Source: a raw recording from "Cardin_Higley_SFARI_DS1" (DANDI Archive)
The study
MeCP2 regulates gene expression; its loss causes Rett syndrome and its excess causes MECP2 duplication syndrome. The authors image the neocortex of awake, head-fixed control, MeCP2 knock-down and MeCP2 overexpression mice to compare large-scale activity.

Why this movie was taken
It is one recording of many, an excerpt from a session of control mouse 02 (female), not chosen for its content. Widefield view of the dorsal neocortex, both hemispheres from above. GCaMP brightens with pooled neural activity (each pixel pools many cells); the authors corrected for blood flow. Left: fluorescence, fixed contrast. Right: dF/F against each pixel's clip mean, smoothed, -2.6% (black) to +3.9% (white). Changes along the midline and rear veins are likely residual blood signal; mottling is noise. Three raw frames (10 Hz) are averaged per frame, 0.3 s apart, 0 to 59.7 s. Every 4th image line was used and enlarged, so fine detail is lost. No motion or bleaching correction was added; the view may be rotated or mirrored; scale not recorded. No stimulus is listed. Wheel speed (2 s means) shows running at about 0-10 s and 28-40 s, otherwise near zero; face movement was higher around these periods.

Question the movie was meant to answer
Does cortical fluorescence change over the minute, where, and does it relate to running or face movement?

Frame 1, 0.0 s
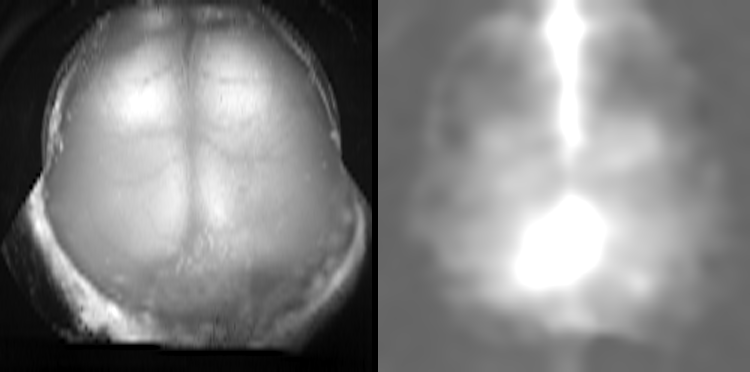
The dorsal neocortex of an awake control mouse is seen from above, its two hemispheres separated by the superior sagittal sinus, with frontal and motor areas toward the nose, somatosensory areas behind and to the sides, and retrosplenial and visual areas at the rear. When neurons fire, calcium enters and GCaMP brightens, so each pixel pools many cell bodies, dendrites and axons. Long-range, callosal and thalamic connections normally coordinate these areas, while in other studies of mice, cholinergic and noradrenergic axons across the dorsal cortex become active with whisking and walking (PMC10238096), a signal that could shift activity over many areas at once. The recording tests whether spontaneous activity here follows such behavioural states, as a baseline for altered MeCP2 dosage.

The mouse is running fast now, with strong face movement, and central and posterior cortex stands about 2-3% above its own clip mean in both hemispheres, while frontolateral cortex lies only about 0.5% above its own. This fits broad, bilateral engagement during locomotion, strongest behind the frontal areas, but one frame cannot show a link. The strongest signal follows the sagittal sinus and saturates over the rear midline veins, so it probably reflects blood volume changes left after correction rather than firing. The bright frontal patches in raw fluorescence may mostly reflect GCaMP expression and optics, not greater activity.

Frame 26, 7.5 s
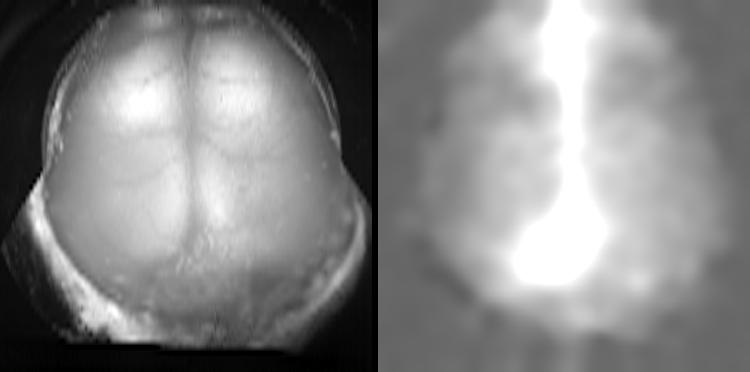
While the mouse keeps running, its cortex holds a raised state throughout, with quick shared fluctuations riding on it. Central and posterior areas of both hemispheres never return to their clip mean: they dip to about 1-2% above it at 2.4 s, peak near 2.5-3.8% at 3.0 s, ease to about 2% around 5 s and rise again at 6.0 and 7.5 s. Running slows from about 22 to 7 cm/s over these seconds while face movement stays high, and the mean cortical level hardly changes. A sustained arousal-linked or facial drive therefore explains the plateau better than speed does, and the bilateral symmetry suits shared callosal, thalamic and neuromodulatory input.

Many of the fluctuations reverse within 0.3-0.6 s, and the sinus and rear venous signal moves with the tissue in the same frames, so part of the fast swing could be residual blood signal; the brain shows no measurable sideways shift. Frontal areas beside the sinus rise in step but stay lower, at about 0.5-1.7%, so the elevation is not uniform.

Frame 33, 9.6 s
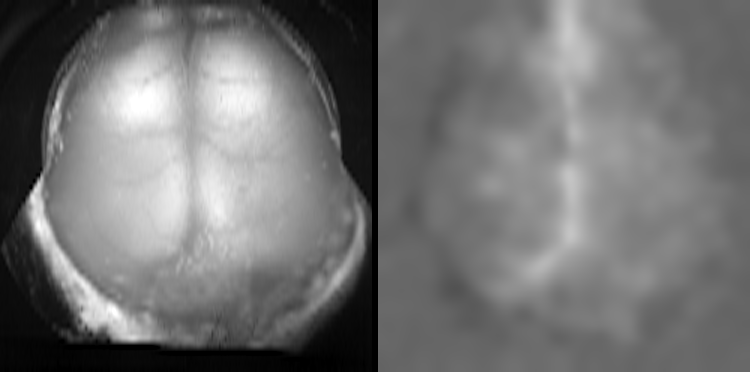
The cortex reaches a brief, shared peak at 7.8 s and then drops to about half its running level as the mouse comes almost to a stop. At the peak, central and posterior areas of both hemispheres rise together, to about 3-3.5% above their clip mean, with an extra-strong patch in one hemisphere's medial central cortex, probably sensorimotor. They fall to about 1.5-2% by 8.1 s and 1-1.5% by 8.4 s, and by 9.6 s a patchy elevation of roughly 0.5-1% remains. The wheel averages about 7 cm/s over 6-8 s but only about 1 cm/s over 8-10 s, while face movement stays high, so the drop fits loss of locomotor drive better than loss of facial movement. The 2 s means cannot show which led.

Losing a little over 40% of the signal in 0.3 s is fast but possible for GCaMP in cortex, where half-decay times range from about 140 to 510 ms with indicator and expression method (PMC4177405), so a burst of firing that stops could produce it. Imperfect blood correction may add to it. At 9.3 s the sinus signal rebounds while most of the cortex barely changes, so vascular and tissue signals are not strictly locked.

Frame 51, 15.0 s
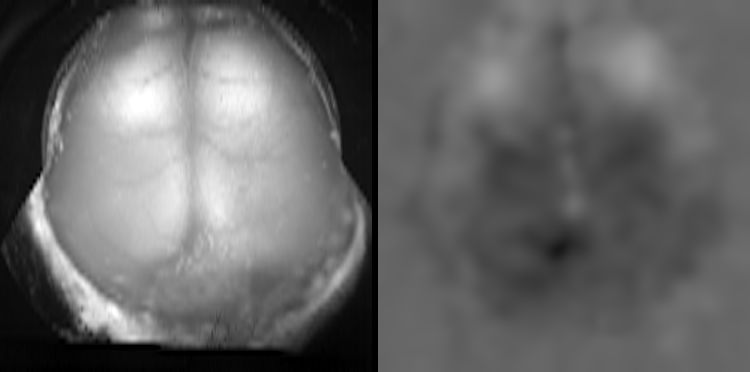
The mouse has stopped running, and its cortex shifts from broad elevation to a frontal-posterior split. After a last shared rise at 10.2 s, central cortex falls first while posterior areas, probably including visual cortex, stay elevated through 10.5-10.8 s, more strongly in one hemisphere. By 11.7-12.0 s central and posterior cortex has sunk below its clip mean; it nears the mean briefly around 13 s and is about 0.7% below it at 15.0 s. The fall accompanies both the end of running and, around 12 s, a halving of face movement, so it fits waning arousal-linked and sensory drive, but it is a single transition, and below the mean does not mean silent.

Frontal cortex escapes the fall: a patch in each hemisphere, probably secondary motor cortex, is faint at 13.2-14.1 s and reaches about 1.3-1.5% above its mean at 15.0 s. The paired patches suggest coordinated frontal activity. They strengthen after face movement has dropped, so sustained facial movement is a weak explanation, though a single twitch would be lost in 2 s means. Opposite signs front and back argue against one global blood or brightness change. The darkest spot, at the rear midline veins, is probably residual blood signal.

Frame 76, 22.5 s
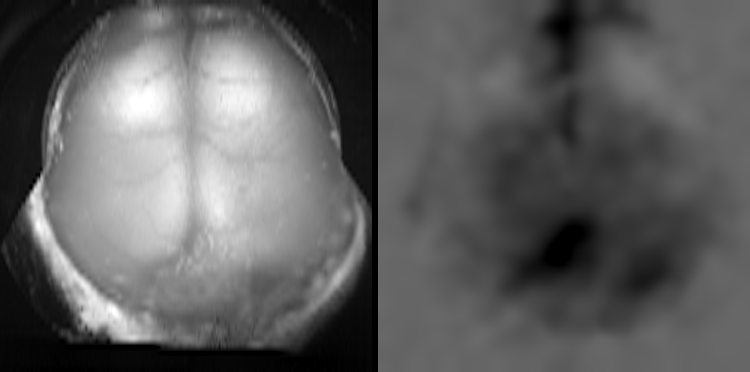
While the mouse stays still, central and posterior cortex remains mostly below its clip mean, so the post-running low now lasts about 10 s. It is not a flat resting level: both hemispheres deepen at 17.4 s, ease at 18.3-18.6 s, drop together at 20.4 s and stay near 1% below the mean through 22.5 s apart from a brief easing at 21.6 s. With the wheel at zero and face movement near its lowest in the clip so far, these shared swings probably reflect drifting arousal or spontaneous network activity more than movement.

The paired frontal patches, probably secondary motor cortex, work in pulses: they fade at 17.4 s, jump to about 1.6-1.8% above their mean at 18.3 s, fade again, flash once more at 21.6 s and are weak by 22.5 s. This recurrence supports coordinated bilateral frontal activity on top of the low, and its presence at low face movement weakens a link to sustained facial movement.

The anterior sinus darkens gradually and the rear midline veins turn strongly negative from 20.4 s, suggesting a slow residual blood-volume change. A second low patch, at the posterior edge of one hemisphere, appears with them, so it may be partly vascular rather than a local loss of visual cortical firing.

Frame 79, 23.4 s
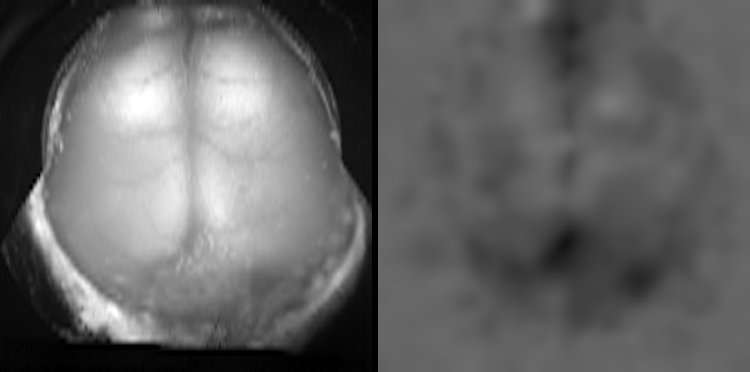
The still mouse's central cortex climbs out of its low again, in both hemispheres and without any running. The sensorimotor and medial areas lighten slightly by 23.1 s and are close to their clip mean by 23.4 s, whereas a posterior band, probably including visual cortex, stays below it. The recovery is therefore regional, which could mean that drive to central areas returns before drive to posterior ones. A small facial movement or spontaneous network activity could do this, but neither can be identified here.

The paired frontal patches brighten modestly at 22.8-23.1 s, then one nearly disappears while the other persists faintly, so the frontal-posterior contrast weakens as central cortex recovers.

The sinus and rear midline veins also lighten by 23.4 s, and the low patch at the posterior edge eases slightly with them. Residual blood signal may therefore contribute to the rebound, and one such swing is still within the range of earlier fluctuations.

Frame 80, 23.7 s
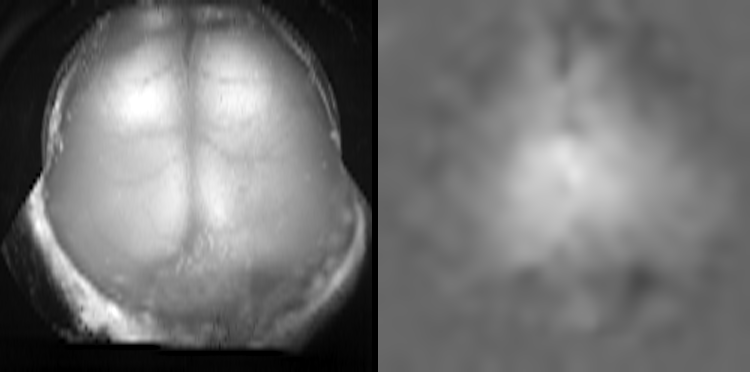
The still mouse's medial cortex now activates abruptly in both hemispheres, turning the slow recovery into a distinct event without running. Within 0.3 s, tissue on either side of the central midline, probably medial sensorimotor, parietal and anterior retrosplenial cortex, goes from slightly below its clip mean to about 1.5-2% above it, nearly equally on the two sides. Lateral cortex rises only about 0.5%, frontal patches hardly at all, and the posterior edge much less, so this is not a uniform brightness change.

So fast and bilateral an onset fits many neurons firing nearly together, perhaps through callosal or thalamic input. A small postural or facial movement, a brief arousal or spontaneous network activity could trigger it; face movement is only slightly higher in this 2 s mean than in the one before, so no trigger can be identified.

The peak lies on the midline, and the rear veins jump from strongly negative to above their mean in the same step, by about 4%, so residual blood signal probably adds to the rise there. But parietal tissue well to the side rises nearly as much as the midline, a plateau broader than light spreading from the veins would be expected to make, which favours a neural part. The brain shows no measurable sideways shift. The frontal patch no longer stands out from the surrounding rise.

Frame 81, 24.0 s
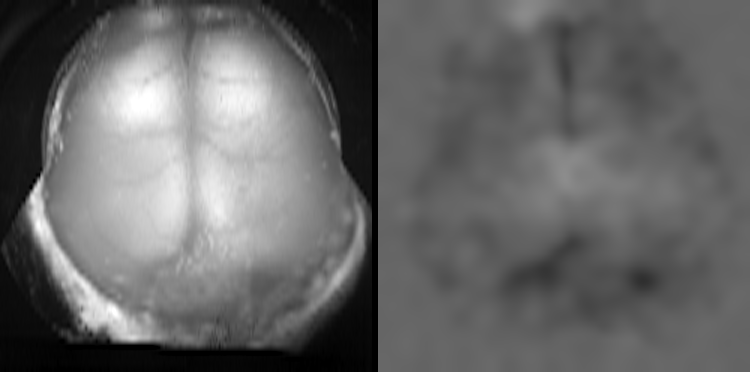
The medial activation fades almost as soon as it appeared: within 0.3 s both hemispheres fall most of the way back, to within about 0.5% of their clip mean beside the central midline, while frontal and lateral cortex lies at or slightly below its own. The still mouse's cortex therefore does not enter a sustained active state. Measured from the low that preceded it, however, medial cortex still keeps about 40% of its rise, so the event has a tail rather than vanishing.

That pace is compatible with firing. In mouse cortex the half-decay time of GCaMP signals ranges from about 140 to 510 ms with the indicator and how it is expressed (PMC4177405), so a volley that stopped within a frame could leave this remnant as calcium is cleared and GCaMP unbinds. A fast decay does not by itself prove it, because the anterior sinus and rear veins turn negative again in the same step and may exaggerate the fall.

A twitch that moved the brain is a weaker candidate, since its surface vessels show no measurable sideways shift; movement in depth cannot be excluded. A small bright patch at the extreme front edge of one hemisphere remains unexplained.

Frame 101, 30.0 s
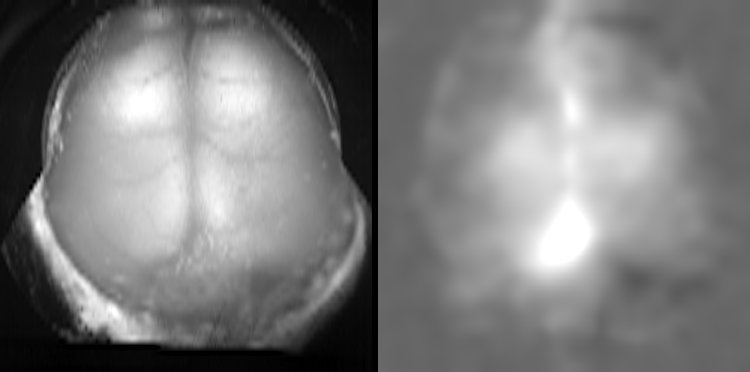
The cortex leaves its resting low for a broadly active state just as the second run begins. Before this, central and posterior cortex sinks again, lowest around 27.0 s, and the paired frontal patches, near or below their mean, flash to about 1.2-1.8% above it for one frame at 27.3 s. At 28.8-29.1 s frontolateral areas of both hemispheres rise to about 0.5-1% while posterior areas lag. At 29.4 s medial and central cortex then jumps by about 1-2% in one frame, and by 30.0 s paired central areas, probably limb sensorimotor cortex, stand nearly 3% above their mean, with the frontolateral rise still present but outshone.

The wheel averages only about 1 cm/s over 28-30 s, so this activation accompanies or precedes the first steps and does not follow established running. Face movement is already higher than in the preceding seconds; in other mice whisker movement starts up to several seconds before walking (PMC10238096). The front-to-centre order could therefore reflect facial movement or motor preparation followed by arousal-linked input and limb feedback.

The medial jump resembles the brief event at 23.7 s, as if the same population burst could either fade or lead into running. The rear midline veins flip from negative to saturated positive by 30.0 s, so residual blood signal probably inflates the midline; the separate bilateral patches are better candidates for neural activity.

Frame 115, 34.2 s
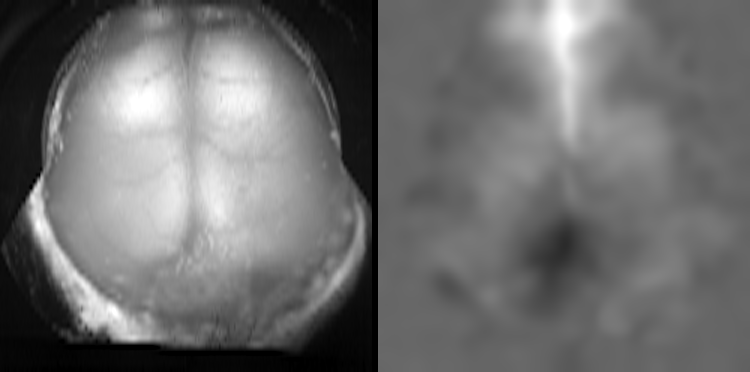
The cortex answers the second run with a strong peak and then relaxes in waves while the mouse is still running. At 30.6 s nearly all of both hemispheres is elevated, most strongly the paired central areas, probably limb sensorimotor cortex, at about 3.5% above their clip mean. About half of this is left by 31.2-31.5 s. The central areas then climb again to about 3% at 32.4 s while posterior cortex holds near 1.5%, and posterior and medial cortex follows with its own rise at 33.0 s. By 34.2 s only a central elevation of about 1% remains, with frontal and posterior cortex near its mean.

The wheel averages 14 and 16 cm/s over 30-34 s and face movement stays high and flat, so neither slowing nor less facial movement explains the first waning. In other mice noradrenergic axons respond transiently during walking while cholinergic ones stay active (PMC10238096), so onset-linked drive that fades could contribute. The separate central wave suggests a regional, probably limb-related component that does not simply follow the global peak.

The sinus and rear veins saturate at 30.6 s, and the rear veins again at 33.0 s together with the posterior rise, so blood signal probably inflates both. By 34.2 s the anterior sinus is strongly positive but the rear midline is negative: these residual signals do not share one time course, and rear midline positivity is not a constant feature of running.

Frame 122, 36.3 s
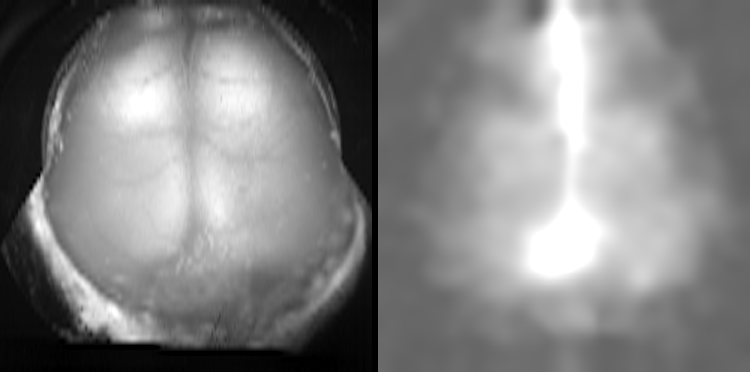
The cortex first loses its posterior activity and then re-engages while the mouse is still running, so the earlier decline was not a simple, lasting adaptation to locomotion. At 34.5-34.8 s central cortex stays weakly above its clip mean, but medial parietal and posterior cortex falls to about 0.5-1% below its own; by 35.4 s central and posterior areas of both hemispheres are back near 1-2%, ease slightly by 36.0 s and surge to about 2-3% at 36.3 s. Sensorimotor and posterior, probably visual and parietal, areas gain most, while frontolateral cortex gains little. The wheel averages 10 cm/s over 34-36 s and 20 cm/s over 36-38 s with face movement unchanged, so the renewed drive probably goes with faster running, through limb feedback, visual input or arousal.

The rear midline swings far more widely: it saturates negative by 34.5-34.8 s, is strongly positive by 35.4 s, eases at 36.0 s and saturates positive at 36.3 s. Such rapid reversals, centred on large veins, suggest residual blood signal or movement in depth rather than retrosplenial firing. The posterior dip at 34.8 s is strongest beside these veins and fades away from them, so it may be largely theirs; at 36.3 s veins and tissue jump together, so part of that surge may not be neural either.

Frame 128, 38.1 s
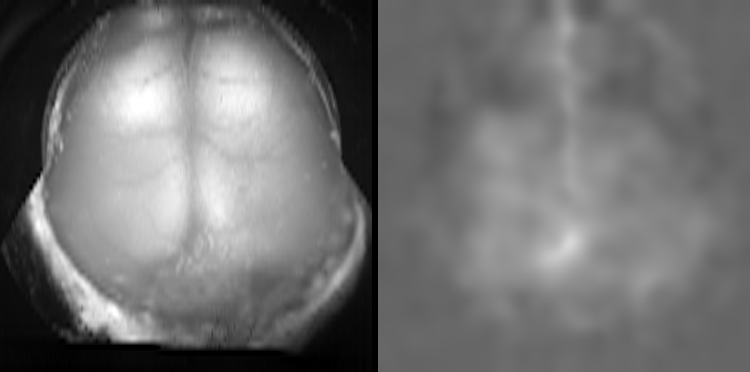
The surge fades over about 1.5 s while the mouse, by the wheel record, is still running, so the cortex again peaks and relaxes within one bout. Unlike the one-frame collapse at 24.0 s, this decline is gradual: paired central areas, probably limb sensorimotor cortex, still stand out at 36.6-36.9 s and weaken by 37.5-37.8 s. Falling firing followed by calcium clearance and GCaMP unbinding could produce such a decay, although a slow return of blood volume could look similar.

Central and posterior cortex stays weakly above its clip mean at 38.1 s, while frontal areas of both hemispheres fall slightly below theirs. This repeats the pattern after the 30.6 s peak, perhaps because limb feedback and visual or arousal-linked input continue as frontal drive wanes.

The sinus and rear veins shrink throughout and drop steeply between 37.8 and 38.1 s, yet the central elevation persists. Residual venous signal therefore probably does not explain all of it.

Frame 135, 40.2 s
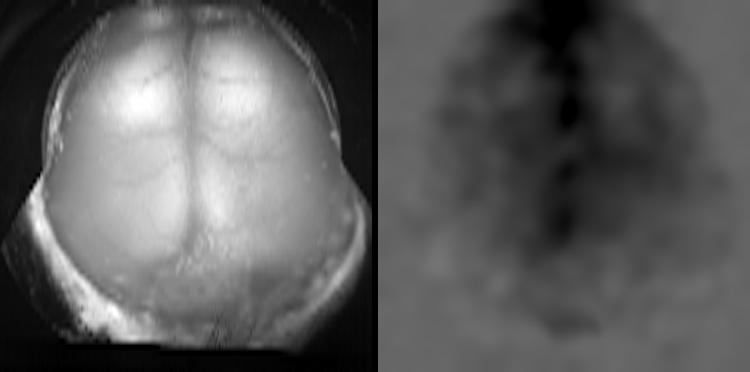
The cortex leaves its active state as the mouse slows to a stop, with the wheel down to about 4 cm/s over 38-40 s, and the decline moves from front to back. After sinking toward its clip mean at 38.4 s, posterior cortex of both hemispheres, probably visual and parietal, rises again at 38.7-39.0 s, more strongly in one hemisphere, while frontal cortex stays low. The posterior rise outlasts the central one through 39.6 s and is gone by 39.9 s, and by 40.2 s frontal, central and medial cortex lies about 1-1.5% below its mean, with far posterior and lateral areas nearer theirs.

Posterior cortex was also the last to fall at the end of the first run, perhaps from lingering visual or arousal-linked input. Frontal cortex, however, was spared then and falls first now, so the earlier frontal-posterior split is not a fixed signature of stopping. Face movement is still fairly high, so its end does not explain the fall.

The rear veins saturate with the posterior rise at 38.7 s, so blood signal may inflate its start, but they then fall away steeply while the posterior tissue of the stronger hemisphere keeps rising at 39.0 s, which makes that later part a better neural candidate. The anterior sinus darkens from 38.7 s and is near saturation by 40.2 s, so residual blood signal probably deepens the frontal and medial fall.

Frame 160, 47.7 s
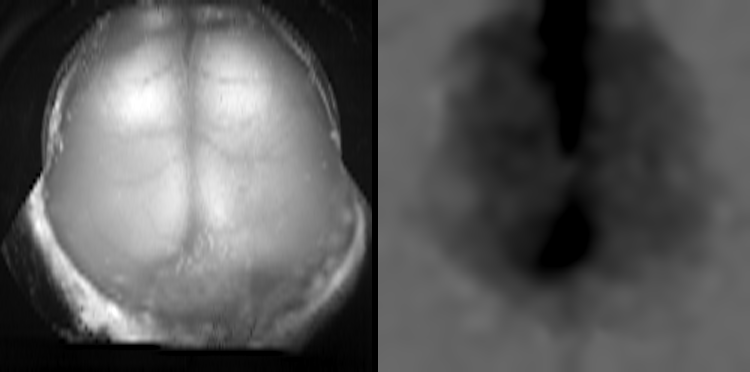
With the mouse now still, its cortex settles into a second post-running low, deeper and more widespread than at 40.2 s. Both hemispheres sink to their lowest at 42.9 s, central cortex about 2.4% below its clip mean, reach nearly as low again at 43.8 s, partly recover at 45.0 s and 46.2-46.5 s, then fall again by 47.7 s without returning to the mean. A low after both runs strengthens the link between running and cortical state. Face movement, by contrast, is still high over 40-42 s and moderate until 46 s while the cortex sinks, so facial movement alone does not keep the cortex raised; waning locomotor, sensory and arousal-linked input probably lowers it. The slow swing within the low suggests that drive still drifts during stillness.

Frontal cortex joins this low, at about 1-1.8% below its mean, and the paired frontal patches of the first stop do not reappear clearly, so that sparing depended on something other than stopping itself.

From about 42 to 45 s the sinus and rear veins saturate negative along almost their whole length, then separate into anterior and rear parts as the tissue recovers. Residual blood signal may therefore deepen the low, especially medially, although the tissue decrease extends well beyond these vessels.

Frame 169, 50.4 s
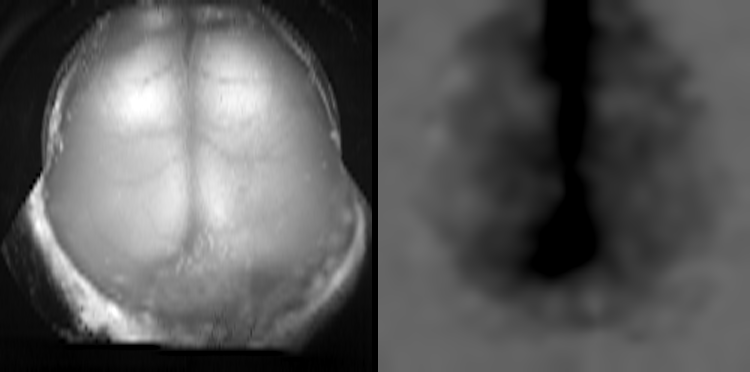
The still mouse's cortex remains in its post-running low, now about 10 s after the wheel stopped, with only a brief attempt at recovery. Central and posterior cortex of both hemispheres eases toward its clip mean at 48.0 s, sinks again by 48.6-49.2 s and stays below the mean through 50.4 s. As no running accompanies this swing, it probably reflects drifting arousal, small facial movements or spontaneous network activity.

The low is not uniform: at 49.8 s paired central areas, probably limb sensorimotor cortex, are especially low, while spots just in front of them are less so, faintly echoed at 50.4 s. These resemble areas that rose during running, so reduced limb-related drive is possible, but the contrast is small.

The sinus and rear veins join into one saturated negative band from 48.6 s, and the rear part is still broad at 50.4 s although lateral tissue has eased slightly. A slow venous change therefore probably runs partly independently of tissue activity, while still darkening the adjacent medial cortex.

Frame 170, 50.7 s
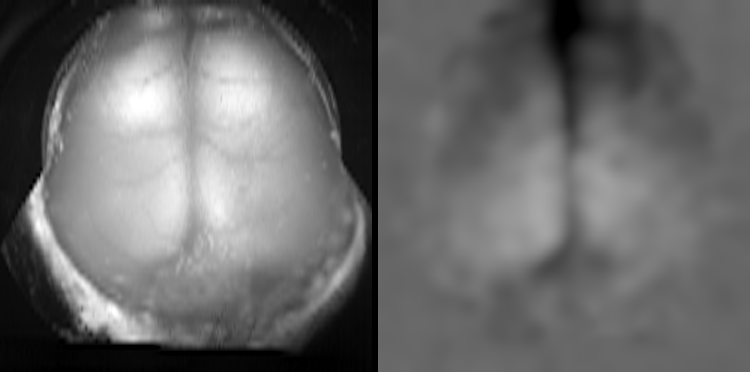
The still mouse's medial and posterior cortex bursts out of its post-running low in both hemispheres, without recorded running. Within 0.3 s, tissue flanking the rear half of the midline, probably retrosplenial, parietal and medial visual cortex, goes from about 1.2-1.8% below its clip mean to about 0.7-1.5% above it, while frontal and lateral frontal areas lighten but mostly stay below theirs. This regional, nearly symmetrical rise suits a synchronous volley through shared callosal or thalamic input. A brief arousal or small facial movement could set it off, but face movement averages no more than moderate here and a single twitch cannot be timed.

It repeats the 23.7 s event closely: the same medial and parietal areas step up by nearly the same amount, so one network or one disturbance probably recurs. The midline looks darker than the tissue beside it only because it started lower; the sinus and rear veins rise at least as much, so blood signal probably inflates the jump medially. Parietal tissue well to the side still rises by more than 2%, a broader plateau than light spreading from the veins should make, and the brain shows no measurable sideways shift, so a neural contribution remains credible. How quickly the signal decays will help separate these.

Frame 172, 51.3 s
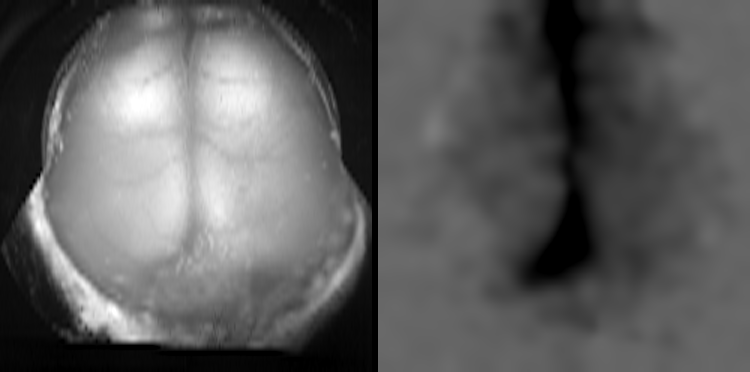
The still mouse's posterior activation lasts only about half a second, and its cortex returns to the post-running low. Measured from that low, retrosplenial, parietal and medial visual areas of both hemispheres still hold about three quarters or more of their rise at 51.0 s, but only about 15-35% at 51.3 s, when they lie about 0.5-1.3% below their clip mean. The frontal-posterior contrast largely disappears, so the event was a brief regional transient, not a switch into an active state.

GCaMP decay from a single instant should slow with time, whereas this signal holds and then drops. Firing that continued, or recurred, until about 51.0 s and then stopped would explain it: calcium clearance and GCaMP unbinding then remove about two thirds of the remainder within 0.3 s, close to the pace at 24.0 s. The two events may therefore differ mainly in how long firing lasted. The rear veins fall faster than the tissue and saturate negative again by 51.3 s, so residual blood signal probably adds to the drop, especially medially. A small facial movement remains an untested trigger.

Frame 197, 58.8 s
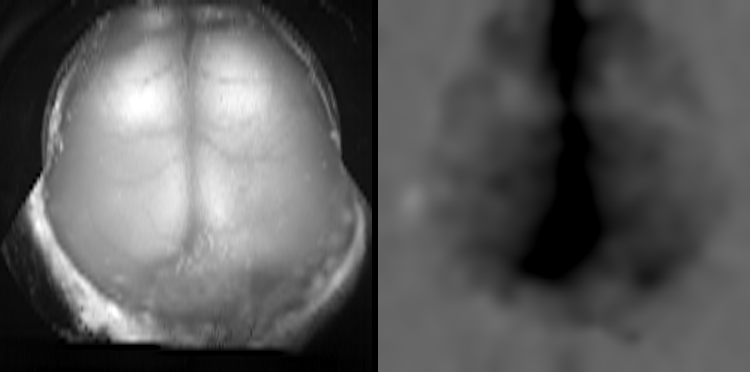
The still mouse's cortex remains in a widespread low nearly 19 s after running stopped, not quite as deep as at 42.9 s, while frontal areas drop out of it, join it and partly recover. From 52.2 to 53.7 s paired frontal patches, probably motor cortex, repeatedly reach or exceed their clip mean, more strongly in one hemisphere, while medial and posterior cortex sinks again, medially to about 2% below its mean. They weaken from 54.0 s, join the general low at 56.4 s and again at 57.6 s, then reappear faintly at 58.8 s, still slightly below their mean. This revises my suggestion that frontal sparing was lost after the second run: it was delayed and intermittent.

Separate frontal and posterior drive could produce this split, perhaps through spontaneous network activity in frontal circuits as arousal-linked input wanes elsewhere. Face movement is among its lowest when the patches are strongest, as it was during the first stop, so sustained facial movement is an unlikely cause, although single twitches cannot be timed.

The sinus and rear veins widen into a saturated negative band as the tissue sinks, so residual blood signal probably deepens the medial low. Uncorrected bleaching could also lower late values, but not create the returning bilateral patches.

